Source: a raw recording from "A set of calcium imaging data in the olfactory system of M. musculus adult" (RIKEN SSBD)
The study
The authors use in vivo two-photon GCaMP imaging in adult mice to compare activity during nasal airflow and during odors at several dilutions, in sensory neurons, their axon terminals in glomeruli, and mitral/tufted cells.

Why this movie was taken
It is one trial of a concentration series (amyl acetate, ethyl hexanoate and blank trials) made to compare odors and dilutions. Here a tracheotomized mouse receives ethyl hexanoate 1:300 (odor and dilution inferred from the file label), with artificial sniffing at one cycle per 0.6 s (inferred). GCaMP3 reports calcium in mitral/tufted cells, inferred to be dendrites in glomeruli; no structure is labelled. Both panels show the same 445 x 24 µm strip, 0.66 µm per pixel. Top: fluorescence in gray, fixed contrast. Bottom: dF/F against the mean of 48-53 s; black no change, red +30%, yellow +80%, white +150% or more, blue -25%, cyan -50%. There are 206 frames, 0.107 s apart, each the mean of 3 scans, covering 48.0-69.9 s of a 73 s recording. Odor onset is not recorded; about 55 s is inferred, and offset is unknown. Motion and bleaching are uncorrected, so shifts or drift can mimic signal changes.

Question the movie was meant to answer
Does calcium signal change along the strip during the odor trial, and if so where, when and in which direction, and does it follow the sniff cycle?

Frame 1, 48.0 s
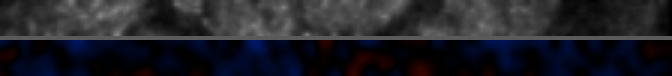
Mitral and tufted cells, the output neurons of the olfactory bulb, are resting between odors here, though probably still receiving input from each artificial sniff. Each of these cells typically sends one apical dendrite into a single glomerulus, where its tuft meets axons from sensory neurons that share one odorant receptor. The strip's mottled GCaMP3 patches, tens of micrometres to about 100 µm wide and divided by dimmer gaps, fit several neighbouring glomeruli filled with such tufts; the gaps would hold periglomerular cell bodies, vessels or unlabelled tissue.

Normally, inhaled odorant opens channels in sensory cilia, the axons release glutamate, and the tufts depolarize and admit calcium. Periglomerular and other local interneurons inhibit in return, so a glomerulus can be excited, suppressed or left unchanged. Because airflow alone can also drive some sensory neurons, sniff-locked calcium may exist before any odor. Ethyl hexanoate, expected near 55 s, will test which glomeruli change, and in which direction.

For now, calcium sits near baseline: dF/F shows only faint, scattered rises and dips, mostly slight dips, that do not follow the outlines of the patches. Noise or small tissue movement could explain them, and a single frame cannot reveal sniff coupling.

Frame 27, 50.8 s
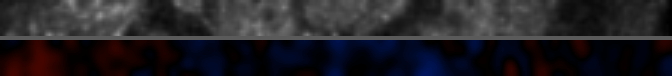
Before the expected odor, the glomeruli already pulse, almost certainly with the artificial sniff. In the end glomerulus, farthest from the dimmest zone, tuft GCaMP3 rises 5-8% above baseline near 48.5, 49.0, 49.6 and 50.2 s, more weakly at 50.8 s, and sinks 3-4% below it in between, a period of 0.6 s. Its neighbours swing by a similar 4-5% at the same period, but peak about 0.2-0.25 s away from it, so one tends to brighten as the other dims. The change of timing falls at the glomerular border, as expected if each glomerulus inherits the input of its own receptor type.

Rhythmic airflow alone locks sensory neurons to the sniff, at least partly through mechanosensation [PMC7378796]. Receptor types driven at different delays, or local inhibition of one glomerulus while another is excited, could set the lag. The glomerulus beyond the central one swings only 1-2%, so airflow drives the glomeruli unequally. Lateral movement of the tissue stays below about 0.2 µm, and a no-odor trial of this strip shows the same rhythm and lag; axial movement is less easily excluded. No change is sustained.

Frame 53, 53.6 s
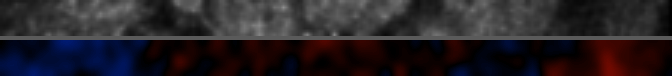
The glomeruli keep pulsing with airflow and show no sustained change. Tuft GCaMP3 in the end glomerulus sinks 4-7% below baseline near 51.2, 51.7, 52.4, 53.0 and 53.6 s and rises 2-4% above it between those lows. The central glomeruli do nearly the opposite, with highs near 51.7, 52.4, 53.0 and 53.6 s and lows near 51.5, 52.1, 52.7 and 53.3 s. A 0.6 s cycle alone accounts for most of the central glomerulus's variation before the odor, so coupling to the artificial sniff is now well supported, although the airflow itself is not recorded.

Probably airflow reaches different receptor types at different delays, or local interneurons suppress one glomerulus while another is excited. The mouse breathes through its trachea, and its own breathing would be unlikely to keep exactly this period. The dim far end pulses with the central glomeruli by about 4%, so its rise to 7-8% at 53.6 s belongs to the same rhythm and is no early odor response.

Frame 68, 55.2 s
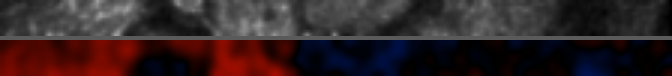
The tufts of two glomeruli, the end one and the next large one inward, have probably begun to respond to ethyl hexanoate. Until 55.0 s both kept their airflow rhythm, the end glomerulus raised near 53.9 and 54.4 s and low near 54.7 s, its inner neighbour swinging by about 5% ahead of it. By 55.2 s GCaMP3 in both is up by roughly 12-13%, more than any earlier swing. One 0.6 s cycle before, at 54.6 s, both were at or below baseline, so ordinary airflow modulation does not easily explain the rise.

Odorant reaching receptors with affinity for it would make these glomeruli's axons release glutamate, which excites the tufts. The rise stops at the inner glomerulus's far border, and part of the dim gap between the two stays near baseline, which argues against movement of the whole strip. The adjoining central glomerulus is 2% below baseline, which is simply the low of its own rhythm, so lateral inhibition is not yet evident. Since onset is only inferred and this is a single frame, a response that persists or repeats with the next sniffs is still needed.

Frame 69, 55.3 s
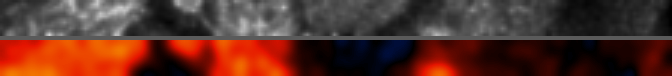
The tufts of the end glomerulus and its inner neighbour are now clearly excited, and the surge continues: in about 0.1 s their GCaMP3 signal climbs from roughly 12% to about 40% above baseline, far beyond the earlier rhythm. Two glomeruli rising together and this steeply suggest a synchronous volley from their sensory axons, probably as one inhalation delivers ethyl hexanoate. GCaMP3 responds slowly, so calcium entry probably began earlier.

Activity also appears in two spots about 20 µm wide, one in the gap between these glomeruli and one at the near edge of the glomerulus beyond the central one. The first reaches nearly 40% and a thin process runs from it toward the inner neighbour, so it is probably an external tufted or other juxtaglomerular cell serving that glomerulus. The second could be such a cell or a sliver of another glomerulus; the rest of that farther glomerulus rises only faintly.

The central glomerulus stays within about 2% of baseline, so lateral inhibition remains unproven. Such selectivity argues strongly against whole-strip movement, but coupling of the response to sniffs needs later cycles.

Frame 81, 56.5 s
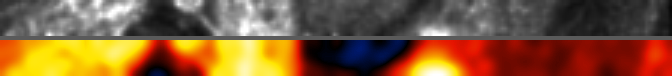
The response to ethyl hexanoate persists, and the glomeruli now behave differently. In the end glomerulus, tuft GCaMP3 oscillates on a raised plateau: about 75-85% above baseline near 55.5, 55.9 and 56.5 s, but 55-60% at 55.7 and 56.3 s. Troughs 0.6 s apart fit one volley of receptor input per sniff. Its inner neighbour instead climbs almost steadily to 90-95%, with the pulses of its resting rhythm no longer visible, probably because input there is less phasic or calcium entry outpaces clearance.

The bright spot beyond the central glomerulus pulses at the same pace, reaching roughly 140%, so it is probably a strongly driven cell or sliver of glomerulus. The rest of that farther glomerulus rises to about 15-30%, highest near the spot, only at 56.5 s.

The central glomerulus loses most of its airflow rhythm: swings of 4-5% shrink to 1-2% around a level about 5% below baseline. Losing both the pulses and the mean points to a loss of tonic, airflow-driven input or to interneuron inhibition, more than to focal drift.

The dim far end also begins to pulse, up to about 15% above baseline. A no-odor trial of this strip shows the same rise there, so switching the air stream, rather than ethyl hexanoate, can explain it.

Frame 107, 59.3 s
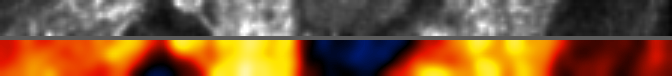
Ethyl hexanoate now recruits a third glomerulus, beyond the central one: tuft GCaMP3 there climbs over about 2.5 s, from roughly 15-30% to about 80% above baseline at 58.9 s, then eases to about 70%. The rise stops sharply at the dim far end, which argues against focal drift. Lower-affinity receptors, rising odor in the nose or slow release from inhibition could explain the delay.

The end glomerulus declines slowly but pulses with every sniff, with lows near 45-50% at 56.9, 57.5, 58.0, 58.7 and 59.2 s. Its inner neighbour stays smooth at 85-95% until about 58.2 s and then begins to pulse too, dropping to about 70% near 59.0 s and returning to 90% by 59.2 s. Its lows fall on the end glomerulus's highs, so the two are now about half a cycle apart, more than before the odor. The sniff delivers the same odorant to both, so receptor delays or inhibition within each glomerulus must differ.

The bright spot also pulses each cycle while its peaks decline from about 140% to 90-100%; adaptation or inhibition could reduce it as the third glomerulus rises.

The central glomerulus stays 5-6% below baseline with its airflow rhythm nearly abolished, yet sinks little further as its neighbour activates, so inhibition from that neighbour is not evident.

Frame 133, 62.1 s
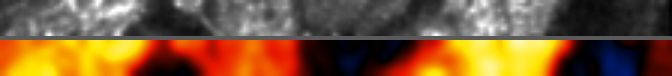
The inner neighbour's response becomes strongly sniff-pulsed as it declines. Its tuft GCaMP3 peaks at 90% near 59.9 s, then about 84, 73 and 68% at successive 0.6 s cycles, with troughs falling from about 60% to 45%, before reaching 44% at 62.1 s. Receptor adaptation or presynaptic inhibition of sensory axons could weaken its drive from sniff to sniff. The third glomerulus meanwhile climbs from about 60-70% to 95%, so the decline is not global.

The end glomerulus keeps its pulses, with lows near 40% at 59.9, 60.5, 61.0 and 61.6 s. At 62.1 s, where its next low should fall, it instead jumps to about 70%, and the third glomerulus and bright spot rise with it, while the central glomerulus begins to leave its suppressed, rhythmless level.

The dim far end pulses for the last time at about 61.2 s and then drops to slightly below baseline. In no-odor and weaker-odor trials of this strip the stimulus-linked changes also end near 61.3-61.6 s, so delivery has probably just stopped. The jump would then be an offset event: inhibition lifting while odorant still lingers at the receptors, or a shift in sniff phase as the odorant thins.

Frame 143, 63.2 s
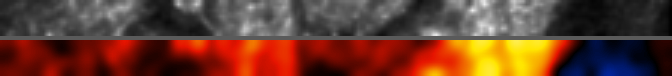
The end glomerulus is losing its excitation. Its tuft GCaMP3 holds near 75% above baseline until 62.3 s, then falls to about 50% at 62.6-62.7 s, where a brief pause may be a last weak pulse, and to about 14% by 63.2 s. Decay over roughly a second fits receptor input being withdrawn or inhibited while calcium clears. Its high at 62.3 s replaces an expected low, so the change at odor offset overrides its earlier sniff phase.

The inner neighbour instead keeps pulsing as it fades, peaking near 55% at 62.4 s and near 40% at 63.0 s, one cycle apart. The central glomerulus regains its rhythm, with highs of about 10% near 62.5 s and 16% near 63.1 s, larger than before the odor, so its suppression has lifted; a return within two sniffs of full-sized pulses is hard to explain by focal drift.

The third glomerulus peaks near 95% at 62.1-62.2 s and eases to about 75%. Odor delivery has probably ended, as the timing of other trials of this strip suggests, and odorant clears from different receptors at different rates; the end glomerulus may also have adapted.

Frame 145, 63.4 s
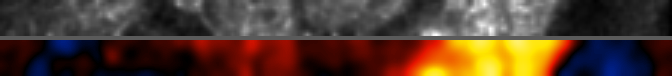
The end glomerulus has now lost essentially all its excitation: tuft GCaMP3 falls from about 14% above baseline to zero by 63.4 s, with patches slightly below it, leaving only a small spot near its inner edge raised. The inner neighbour falls from about 33% to 14%, though part of that is the downswing after its 63.0 s pulse. Receptor drive to the end glomerulus has probably stopped or been strongly inhibited, leaving calcium to be pumped out. The time is close to its earlier 0.6 s trough phase, so part of the dip may be a sniff low, and the next cycle should show whether input remains.

The third glomerulus holds near 75-80%, and the bright spot beside it swings up from roughly 60% to 85% in another pulse, so neither the odor-driven activity nor the focal plane has been lost everywhere. Slower odorant clearance or continuing input could sustain them.

The central glomerulus slips from about 17% to 9%, the downswing of its returning airflow rhythm, and stays above its earlier suppressed level.

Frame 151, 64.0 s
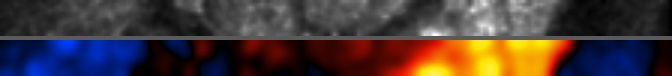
The end glomerulus passes from recovery into suppression: its tuft GCaMP3 falls from about baseline to 13% below it by 64.0 s. A whole 0.6 s cycle goes by without a pulse, so the low at 63.4 s was not just a sniff trough. Because its resting calcium included an airflow-driven pulse, this undershoot probably means that this drive is gone: adapted sensory axons may no longer respond even to airflow, or interneuron inhibition outlasts the odor drive. The fall stops at the glomerulus's inner border, which argues against bleaching or whole-strip movement.

The central glomerulus instead pulses, from near 10% at 63.4-63.5 s to about 25% at 63.8 s and back to about 10%. This peak comes one cycle after its 63.1-63.2 s high and exceeds its pre-odor swings, so its sniff-driven input has returned strongly. The inner neighbour pulses with it while fading below 10%.

The third glomerulus eases only from about 80% to 65-70%, so its calcium decays more slowly than in the end glomerulus or its input continues. The bright spot beside it still pulses, but now highest as the central glomerulus is low.

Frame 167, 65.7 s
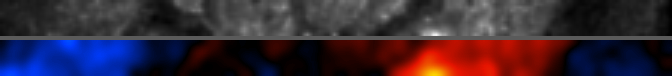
The third glomerulus is now losing its excitation too, more than a second after the end glomerulus. Its tuft GCaMP3 falls steadily from about 65% above baseline to 40% near 65.0 s and 20% by 65.7 s. The fall, with a time constant near 1.6 s, is about four times slower than the end glomerulus's, so the indicator itself does not set it; receptor input is probably being withdrawn gradually, perhaps as odorant clears from its receptors.

The bright spot at its edge still pulses, peaking near 100-110% at 64.1, 64.7 and 65.2 s with lows of about 65% between. The central glomerulus pulses nearly in opposition, reaching 26% at 64.3 s and 22% at 65.0 s, then less. Before the odor these two pulsed together, so the spot's preferred sniff phase has shifted by nearly half a cycle while the central one's has not.

The inner neighbour is back at baseline and pulses by about 5% at 0.6 s, the same size and nearly the same phase as before the odor, so its airflow drive has survived the response. The end glomerulus nevertheless stays 17-18% below baseline without pulses, so its silence is local: adapted axons or lasting inhibition fit.

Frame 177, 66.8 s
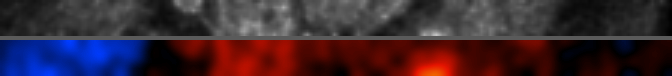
The inner neighbour's sniff pulses are growing now that its odor response has ended. Its tuft GCaMP3 dips to 5% below baseline at 65.9 s, rises to about 10% above at 66.2 s, returns to near baseline by 66.5 s and reaches 18% at 66.8 s, one cycle later. The last rise fills the glomerulus to both borders and keeps the pre-odor phase, so airflow probably drives its sensory axons with increasing effect as inhibition or adaptation eases, with residual odorant a possible aid.

The bright spot does the opposite, near 80-90% at 65.9 and 66.5 s but about 55% at 66.2 s and 40% at 66.8 s. Its input, or inhibition onto it, now peaks about half a cycle away from its neighbours'. The spot lies at the edge of the scan, where movement matters most, but lateral movement here stays well below a micrometre.

The third glomerulus keeps decaying, to below 10%, as its input wanes. The end glomerulus stays 17-18% below baseline without its pre-odor rhythm, so its suppression outlasts recovery next door.

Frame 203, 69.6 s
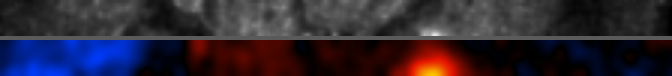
The inner neighbour's tufts now follow the sniff about twice as strongly as before the odor. Their GCaMP3 signal is near 5-10% above baseline at 67.1, 67.7, 68.4, 69.0 and 69.6 s, but 20-30% at 67.4, 68.0, 68.6 and 69.3 s. These highs keep the phase of the pre-odor rhythm, as expected if airflow supplies the input; residual odorant, or enhancement as inhibition or adaptation wears off, could enlarge it. No such growth occurs in a no-odor trial of this strip, so the odor is probably needed.

The bright spot alternates with it, its highs declining from about 80% to 60% and its lows from 35% to 20%, as a separate input with a different delay might. The bright cell-like patch in the gap rises and falls with the inner neighbour, again as if it belonged to that glomerulus.

The third glomerulus reaches baseline by about 68 s, so its odor drive has probably ended. The end glomerulus remains 17-18% below baseline almost without pulses; local adaptation or inhibition fits better than bleaching, since its neighbours are not similarly depressed.

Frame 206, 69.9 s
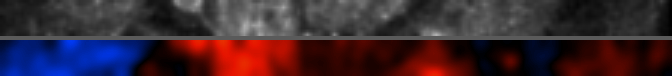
The inner neighbour's tufts show another sniff-timed pulse. Their GCaMP3 signal climbs from about 9% to 16% and then 27% above baseline within 0.2-0.3 s, and holds there at 69.9 s. It peaks one 0.6 s cycle after the 69.3 s high, so airflow, perhaps with residual odorant, probably delivers a synchronous receptor volley each inhalation. The bright cell-like patch in the gap beside it rises in step to about 20%, as an external tufted cell sharing that input might.

The bright spot beyond the central glomerulus falls from about 60% to 28%, repeating its alternation. The central glomerulus and far end also lift by less than 10%, in their own resting rhythm.

The end glomerulus stays 16-18% below baseline without a pulse, and the third glomerulus stays near baseline. The end glomerulus keeps its resting dendritic texture, only dimmer, so focal drift is an unlikely cause. About 15 s after the odor response began, then, neighbouring glomeruli have not recovered alike: one is strongly coupled to sniffing and another is still suppressed, probably by local adaptation or inhibition.

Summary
Mitral and tufted cells extend apical dendrites into glomeruli, where sensory axons sharing one odorant receptor excite them and local interneurons inhibit them. GCaMP3 therefore reports calcium driven by each glomerulus's own balance of input. From 48 to 55.0 s the tufts pulsed by about 5% every 0.6 s, with the end glomerulus out of step with its neighbours, as airflow alone would do. From 55.2 s, probably as ethyl hexanoate arrived, the end glomerulus and its inner neighbour rose together, reaching about 40% by 55.3 s and 80-95% by 56.5 s. A third glomerulus joined more slowly, reaching about 80% at 58.9 s and 95% at 62.1 s. The central glomerulus between them sank about 5% and lost its airflow pulses until about 62 s. The end glomerulus collapsed between 62.3 and 63.4 s, then stayed 15-18% below baseline. The third decayed later, from about 64 to 68 s. The inner neighbour kept a sniff rhythm after its response, which grew from about 66 s. Staggered receptor input, adaptation and inhibition probably produced these different time courses.

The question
The movie largely answers yes. Calcium changes by glomerulus: frames at 55.3 and 62.1 s show excitation of two and then three glomeruli beside a central one that is not excited, and 65.7 and 69.9 s show the end glomerulus below its resting level. The changes stop at glomerular borders and lateral movement stays well below a micrometre, so whole-strip movement cannot explain them. Suppression of the central glomerulus is small in level but clear in its rhythm, and a no-odor trial does not show it. Coupling to the sniff is strong: pulses at 0.6 s run from the start, persist through the odor in the end glomerulus and bright spot, and appear in the inner neighbour from about 58 s. Odor shifts their phases and can abolish them. No sniff signal is recorded, so the link rests on the period. The excitation of the three glomeruli is absent from the no-odor trial, which supports attribution to odor; the far end's rise of 10-20% also occurs without odor and is not a response to ethyl hexanoate. Delivery probably ran from about 55 to 61.5 s, judging from all trials, but exact latencies remain inferred.

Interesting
First, the end glomerulus undershoots for at least 6 s and loses its airflow pulses. The same happens after ethyl hexanoate at 1:2700. Amyl acetate at 1:100 holds it at a similar level, about 15% below baseline, with little pulsing, but only while the odor is present. That level is therefore probably what remains when airflow-driven input is removed. I am fairly sure the drop is neural, less sure whether adapted axons or inhibition cause it. In other work, suppressed mitral/tufted calcium was nearly always matched by reduced glutamate input [PMC8059884]. Imaging axon terminals, and blocking GABA receptors, would separate these.

Second, the third glomerulus is recruited about 2 s late and outlasts the first. Ethyl hexanoate at 1:2700 raises it only weakly, while amyl acetate at 1:100 excites it within the first sniffs, so the delay belongs to this odor and dose. Low receptor affinity, slow odorant build-up and clearance, or released inhibition remain possible. Measuring odor concentration and sensory axon calcium would help.

Third, after the response the inner neighbour pulses about twice as strongly as before, at its original phase, while the bright spot beyond the central glomerulus has shifted by nearly half a cycle and alternates with it. Enlarged pulses also follow the other odor trials but not the no-odor one. Residual odorant or altered inhibition could explain both; imaging at altered sniff rates, with airflow stopped as a control, would test it.

